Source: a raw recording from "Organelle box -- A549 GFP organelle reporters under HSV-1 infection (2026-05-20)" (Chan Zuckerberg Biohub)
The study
The archive films live A549 human lung adenocarcinoma cells, each well carrying one of eight GFP-tagged organelle markers, uninfected or given mCherry-tagged herpes simplex virus 1 (HSV-1) at MOI 3.

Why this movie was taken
It is one of 16 fields of infected well B4 with the VPS35 marker; 9 uninfected fields (well A4) are the control. Fields of a well may overlap and are not independent replicates. Nobody chose it for what it shows. Four panels of one field: top left, GFP-VPS35 (retromer / endosomes), the archive's maximum projection, which may not span the cells' whole depth; top right, label-free phase reconstructed from brightfield, one plane; bottom left, viral mCherry, a signal that fills infected cells, one plane; bottom right, Hoechst (DNA), one plane. Spinning-disk confocal, 0.349 µm per pixel. Eight frames, at 0, 3, 6, 9, 12, 15, 18 and 21 h after virus was added; cells can move, divide or detach unseen between frames. Fluorescence is reduced in size, with fixed contrast and gamma 0.7; the brightest parts can saturate. No correction for bleaching, drift or focus.

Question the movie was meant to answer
Over 21 h after HSV-1 is added, do the VPS35 signal, cell shape, viral mCherry and nuclear DNA stain change, and if so when and in which cells?

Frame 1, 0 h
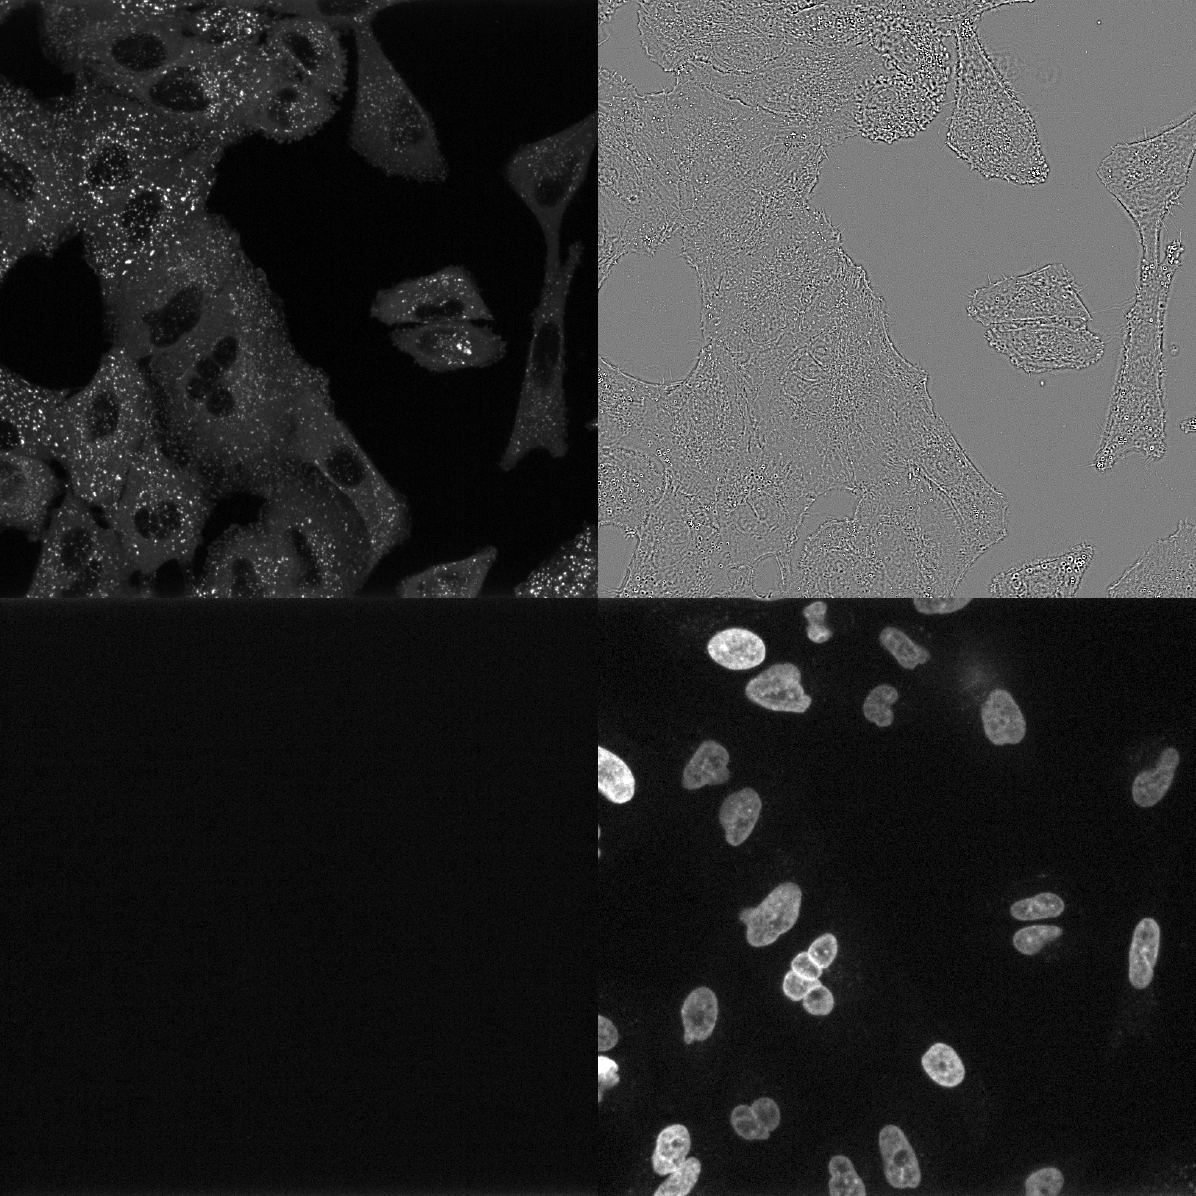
These A549 lung epithelial cells keep membrane proteins in circulation partly through retromer, a complex in which VPS35 is the scaffold. From other work, VPS35 is recruited from the cytosol onto endosomes, where retromer sorts cargo back to the Golgi or plasma membrane and away from lysosomes. HSV-1 enters cells, delivers its DNA to the nucleus and transcribes its genes there, so mCherry should report viral gene expression rather than entry. The experiment asks whether infection then alters the endosomes, cell shape and nucleus.

At 0 h the cells look uninfected, with no mCherry above background in any of them; virus may already be bound, but this would not show it. GFP-VPS35 marks many separate puncta across the cytoplasm over a dimmer, probably cytosolic haze, and is largely excluded from nuclei. Puncta number and brightness already differ between neighbours, so each cell needs comparing with itself. Most cells are flat and spread in a joined sheet; a few are isolated, including a closely apposed pair that may be recent daughters. Hoechst shows textured chromatin with darker areas, probably nucleoli. One large cell carries a cluster of four nuclear lobes or nuclei, and a few other nuclei are lobed, so abnormal nuclear shape predates any viral effect.

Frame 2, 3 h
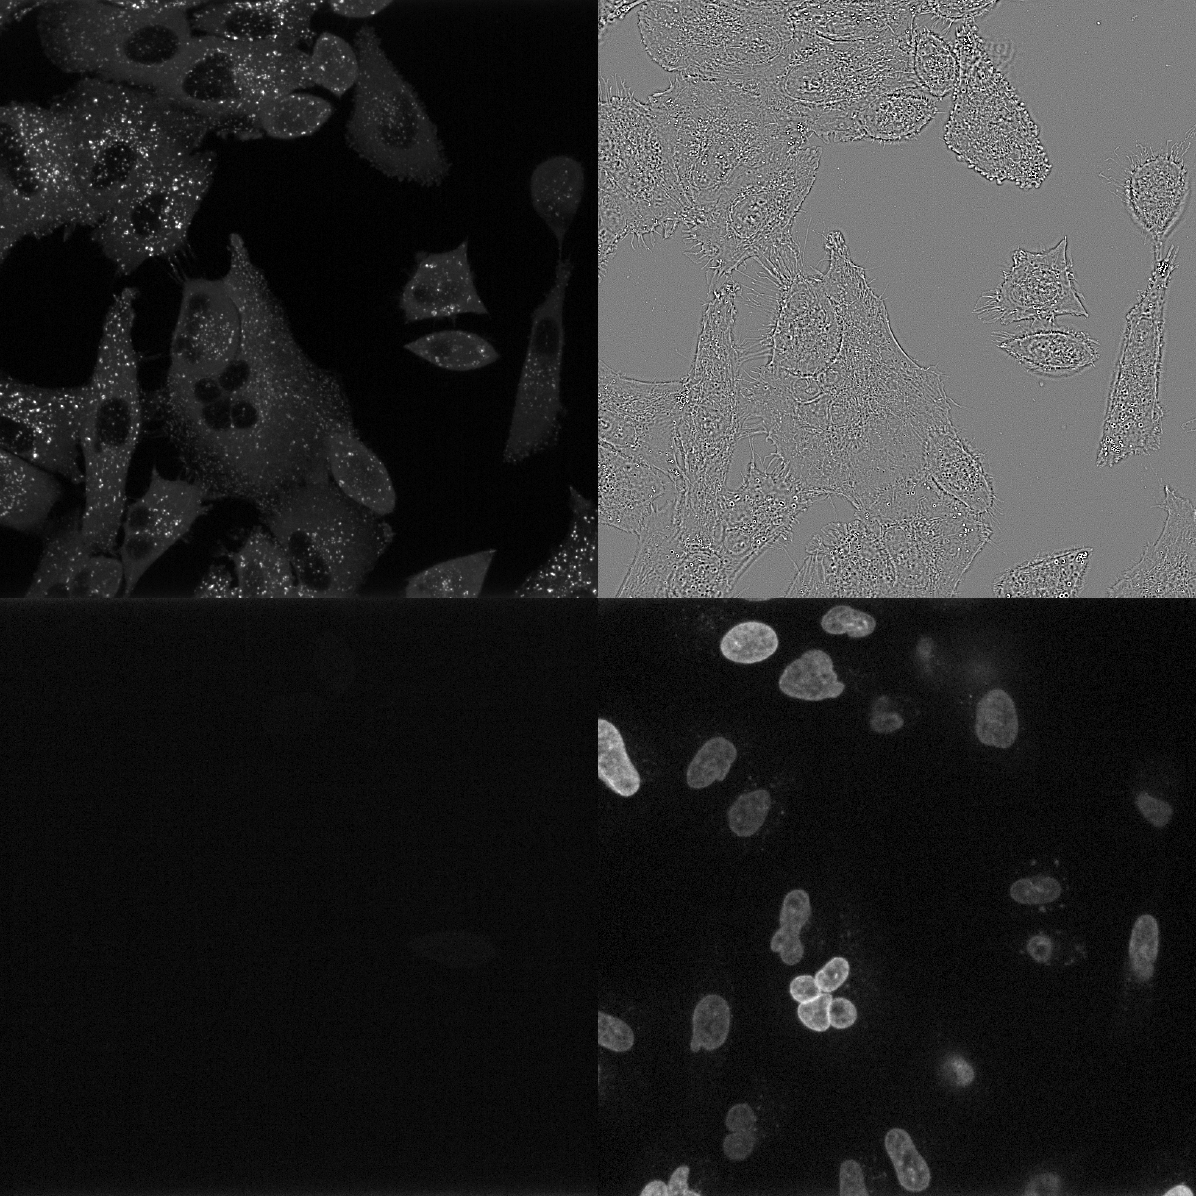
Many cells are pulling in and loosening their contacts, while the first viral expression is only just detectable. The sheet has split around the multinucleate cell, and fine retraction fibres bridge or fringe the new gaps, so cells are probably contracting while some adhesions hold. The apposed pair has shrunk and separated, and an isolated cell has drawn its body into a compact, tailed shape.

Very faint mCherry appears in the lower cell of the pair and two compact cells at the sheet's upper edge. This suggests early viral gene expression there, although greater thickness could help lift their signal. Other contracting cells show none, so contraction precedes detectable reporter. Uninfected cells spread over the same three hours, whereas cover here falls from about 60% to 53% of the field, so simple handling is an unlikely cause and infection or the inoculum a likelier one.

VPS35 remains punctate in spread cells, arguing against general loss of retromer from endosomes. Some compact cells show fewer distinct puncta over haze, perhaps from crowding or partial release. Their nuclei look smaller, dimmer or blurred, and the lower pair cell's is ring-like; rising out of the Hoechst plane could explain much of this.

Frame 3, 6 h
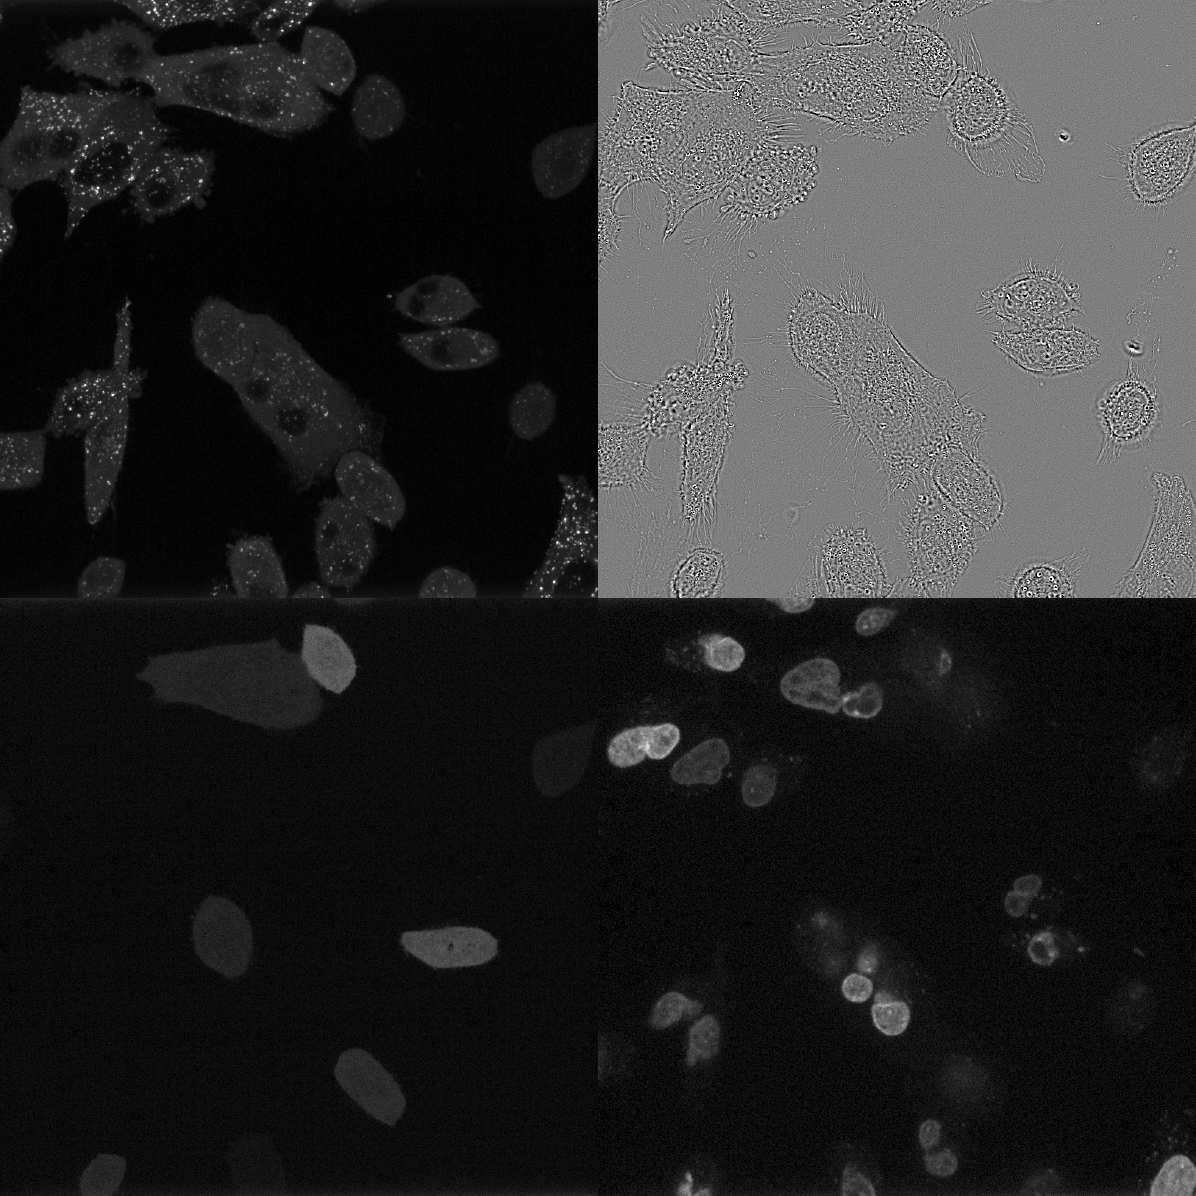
Viral gene expression now clearly differs between cells. The lower cell of the pair and a compact cell at the sheet's upper edge show the strongest mCherry, while its partner and the multinucleate cell show none detectable. Uneven viral dose or timing of genome activation probably explains this.

The other faintly positive upper-edge cell has lost its separate outline. Even, dim mCherry now fills a larger area containing its nucleus and its neighbour's, suggesting fusion and reporter dilution, although tight overlap remains possible.

That smaller nucleus and the lower pair cell's both have a dark interior and bright Hoechst rim. In HSV-1 infection, replication compartments push chromatin outward, so this now seems likelier than focus alone.

Contraction has spread beyond mCherry-positive cells: isolated cells have rounded, leaving long retraction fibres, and the sheet has broken up. Rounded cells show few, dim VPS35 puncta with or without mCherry, while less compact cells keep bright ones, so endosomal change follows shape more closely than reporter level.

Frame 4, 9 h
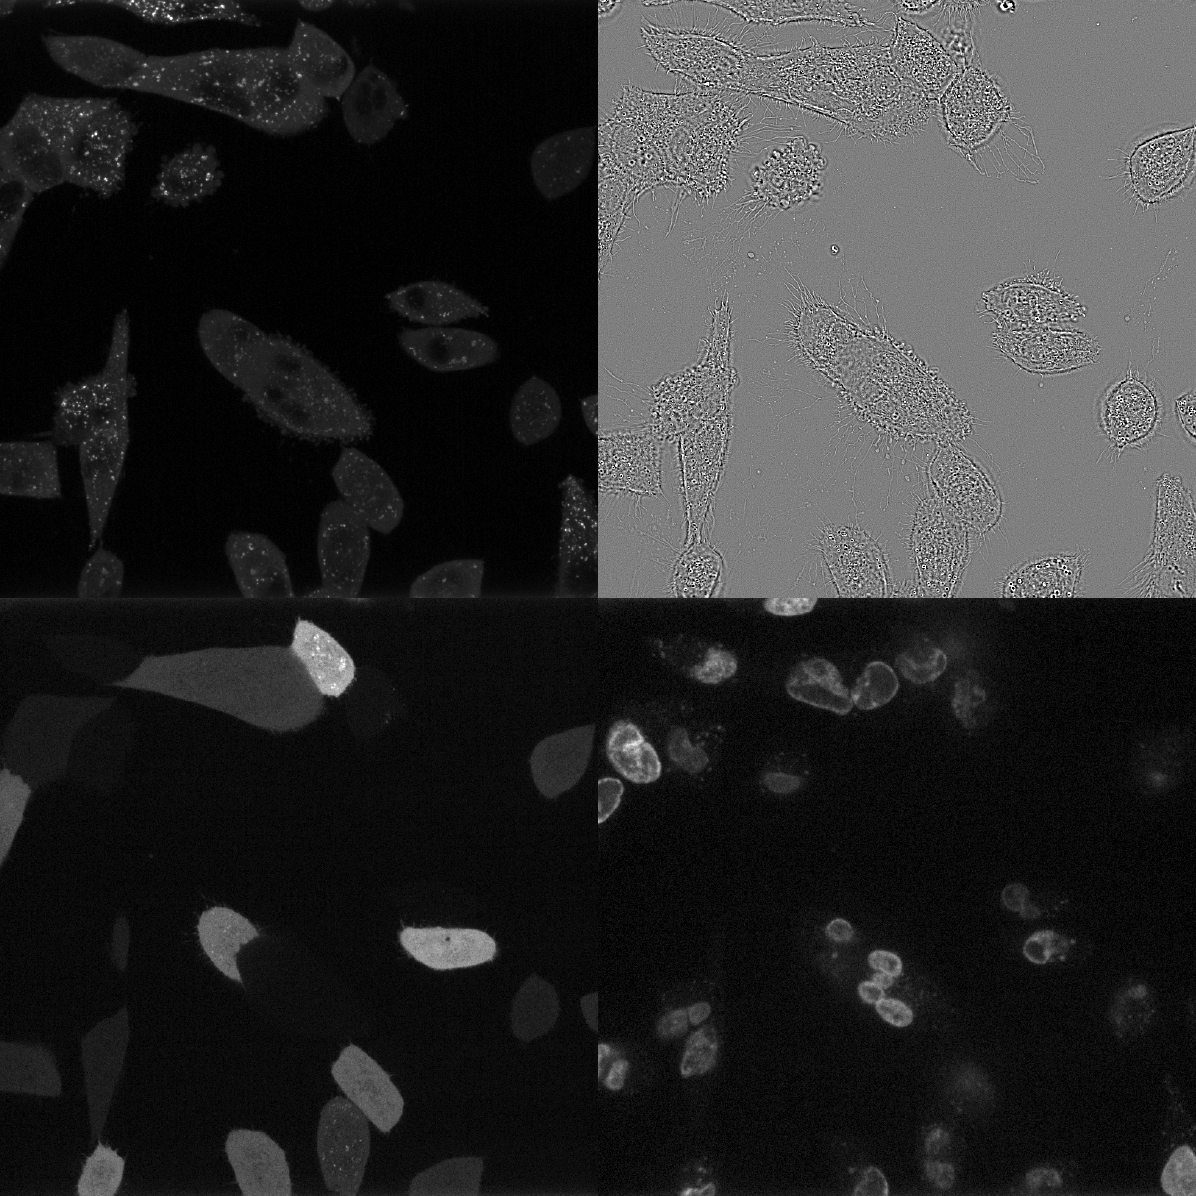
Viral gene expression has spread to most cells. Rounded cells that lacked detectable mCherry at 6 h now show it faintly, so contraction preceded a measurable reporter in them. Earlier positives have brightened, and the strongest, at the sheet's upper edge, now has bright mCherry spots, perhaps aggregates or degradative compartments.

The suspected fused cell brightened evenly. Its smaller nucleus has swollen into a Hoechst-rimmed ring and its larger one has become patchy, consistent with both supporting replication in shared cytoplasm. Fusion is not general: a sharp mCherry edge separates the multinucleate cell from its bright neighbour. The multinucleate cell has contracted and its mCherry is barely above background. Its nuclei have bright Hoechst edges, but no more clearly than at 0 h, so they are not yet good evidence of replication compartments.

VPS35 puncta no longer follow shape simply. A compact, mCherry-negative cell that detached from the sheet keeps many bright puncta, while a newly faint-positive, elongated upper cell, which already had few, has lost about half of those left. This suggests infection-linked endosomal change, though not in every positive cell.

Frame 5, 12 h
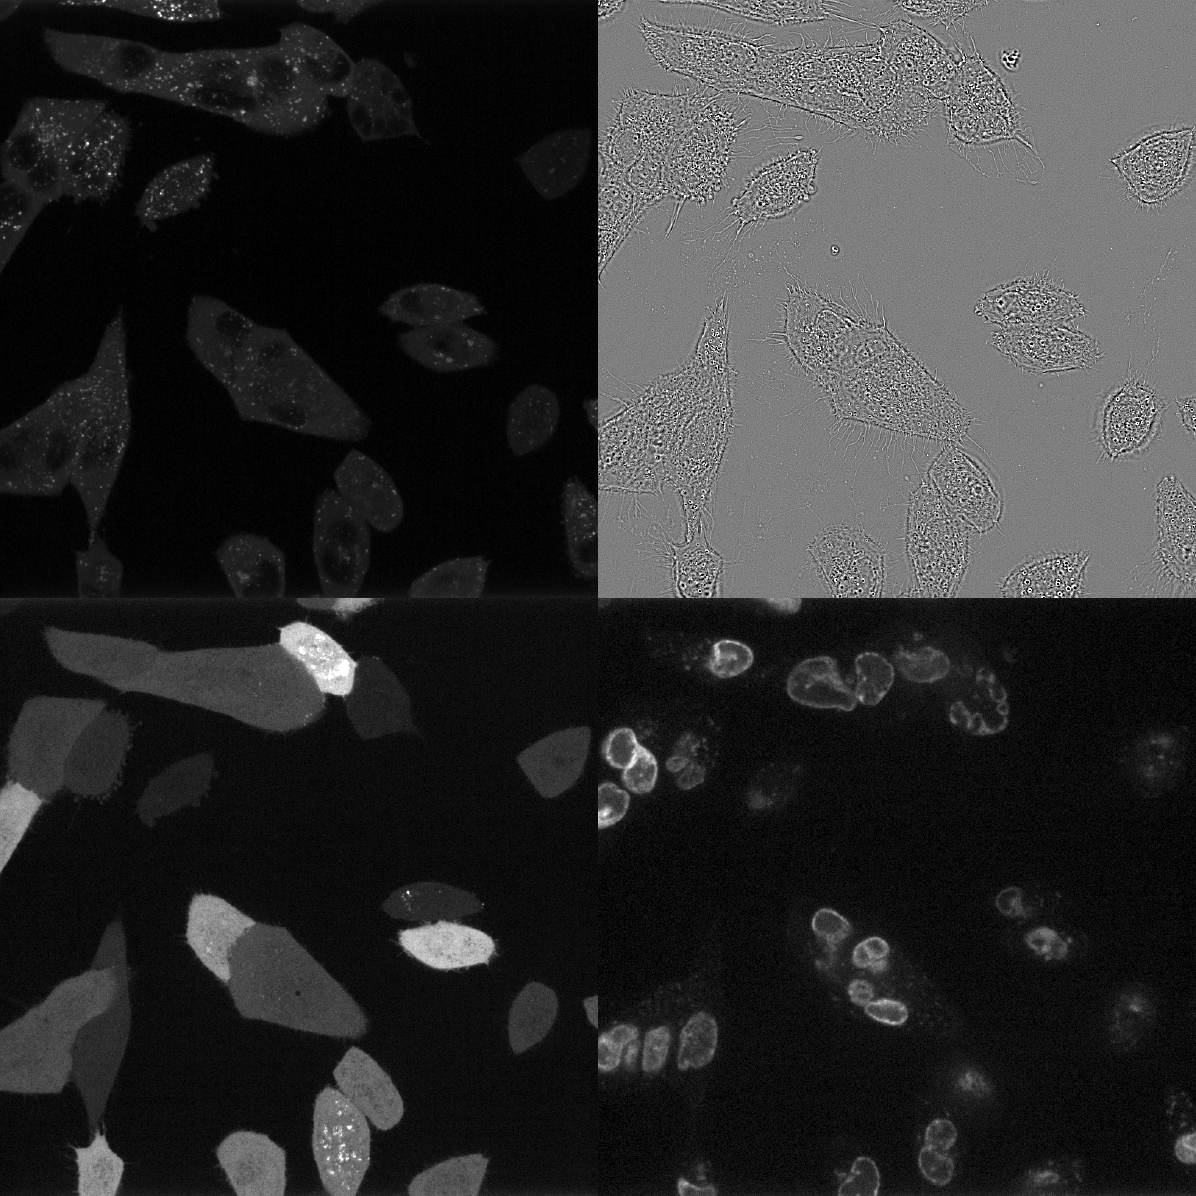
Viral gene expression has now reached most of the cells that lagged. The multinucleate cell fills evenly with mCherry, as do the detached compact cell and, more faintly, the pair's upper member. The multinucleate cell's Hoechst edges have become clearer in some nuclei as the reporter rises, so here the two signs appear at about the same time. Its sharp border with its brighter neighbour persists, arguing against fusion there.

Fusion has probably occurred at the lower left. A blebbing cell without detectable mCherry at 9 h and the positive cell beside it now form one evenly labelled area spanning several nuclei, as if reporter had spread into it, while a sharp edge still divides this area from a dimmer, spindle-shaped cell. Overlap cannot be excluded. The elongated upper cell matches the suspected fused cell in mCherry only approximately and keeps a faint edge, so similar expression in touching cells is likelier.

Contraction has partly reversed: several cells have re-spread. The one beside the brightest cell now has chromatin outlining several dark areas, perhaps replication compartments in a lobed nucleus. mCherry spots have enlarged or multiplied in two cells, and in the spotted cell near the lower edge many overlie its nuclei.

The detached cell keeps bright VPS35 puncta despite expressing mCherry, as does a cell at the field's upper edge still without detectable mCherry. Viral expression alone does not predict endosomal change.

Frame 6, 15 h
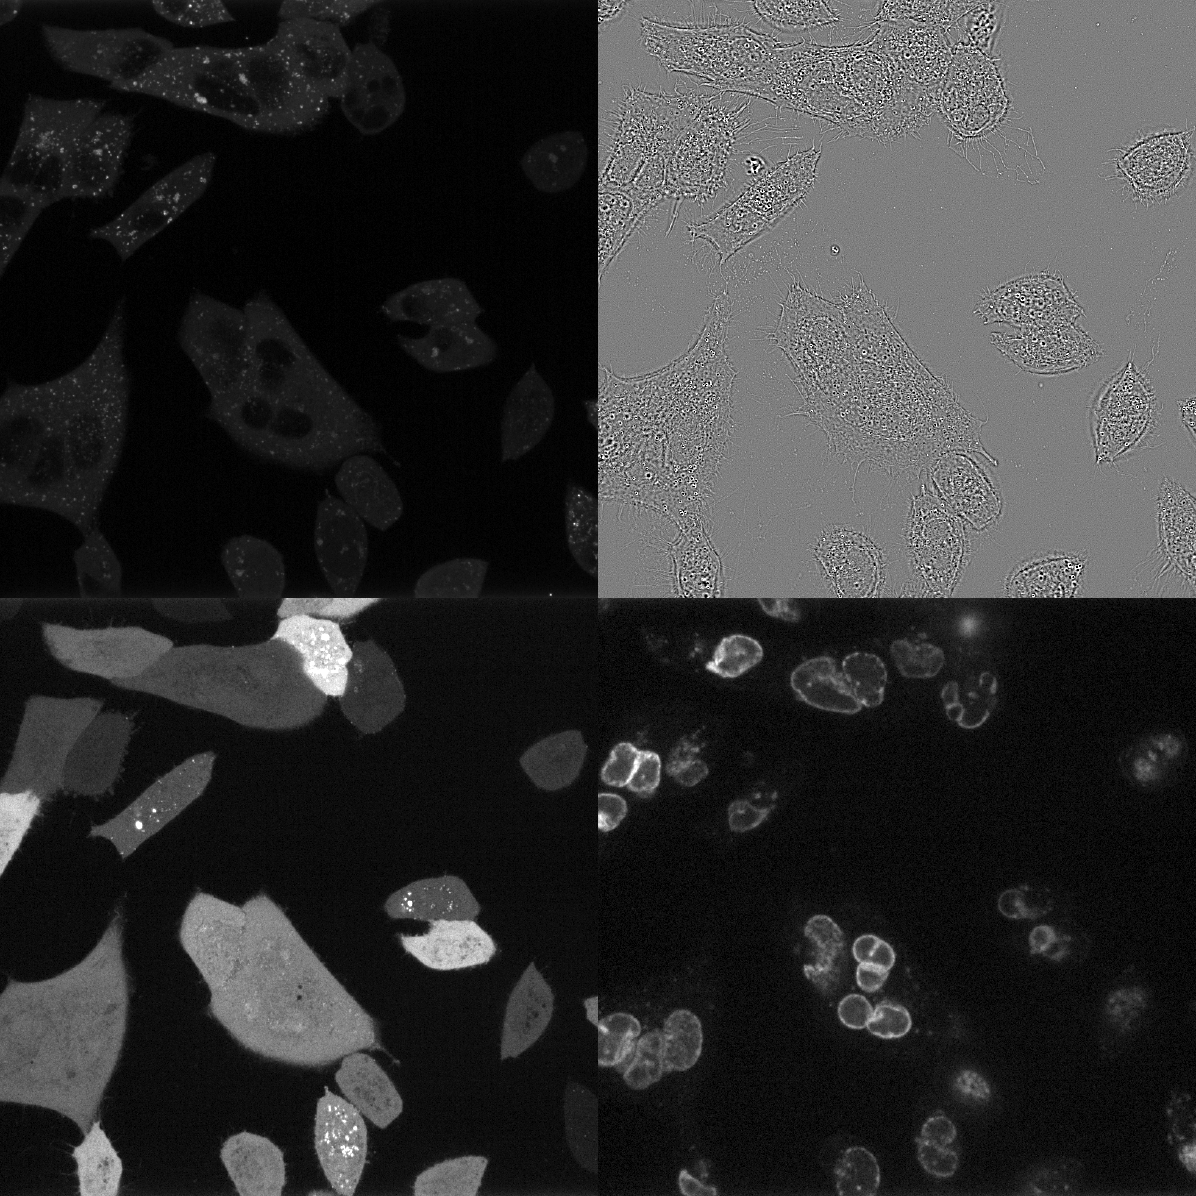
Neighbouring infected cells have probably fused at the lower left. There the brighter area and the dimmer spindle-shaped cell, divided by a sharp mCherry edge at 12 h, have become one even field with several large nuclei drawn into a cluster, as expected if reporter mixes through opened membranes. In other HSV-1 infections, viral glycoproteins at the cell surface drive such syncytia.

Contact alone is insufficient, because the pair and the brightest cell keep sharp borders. Equal reporter is also not proof of fusion. The multinucleate cell's mCherry has risen nearly threefold and almost caught up with its bright neighbour, but the neighbour has not dimmed, as reporter draining through an opening should make it do, and a faint edge still runs between them. The elongated upper cell is now brighter than the adjoining suspected syncytium across a clear edge, so those two are separate.

The multinucleate cell's nuclei have become rounder and larger, with thin Hoechst rims now far clearer than before infection, consistent with expanding replication compartments. In other cells, chromatin moves outward as these compartments enlarge (PMC6832731). Its VPS35 is mostly haze with few puncta, whereas the upper suspected syncytium retains bright, coarser puncta, perhaps enlarged or clustered endosomes.

The detached cell has elongated and gained bright mCherry spots while keeping VPS35 puncta. The spots do not coincide with the puncta, so reporter is not simply collecting in retromer endosomes.

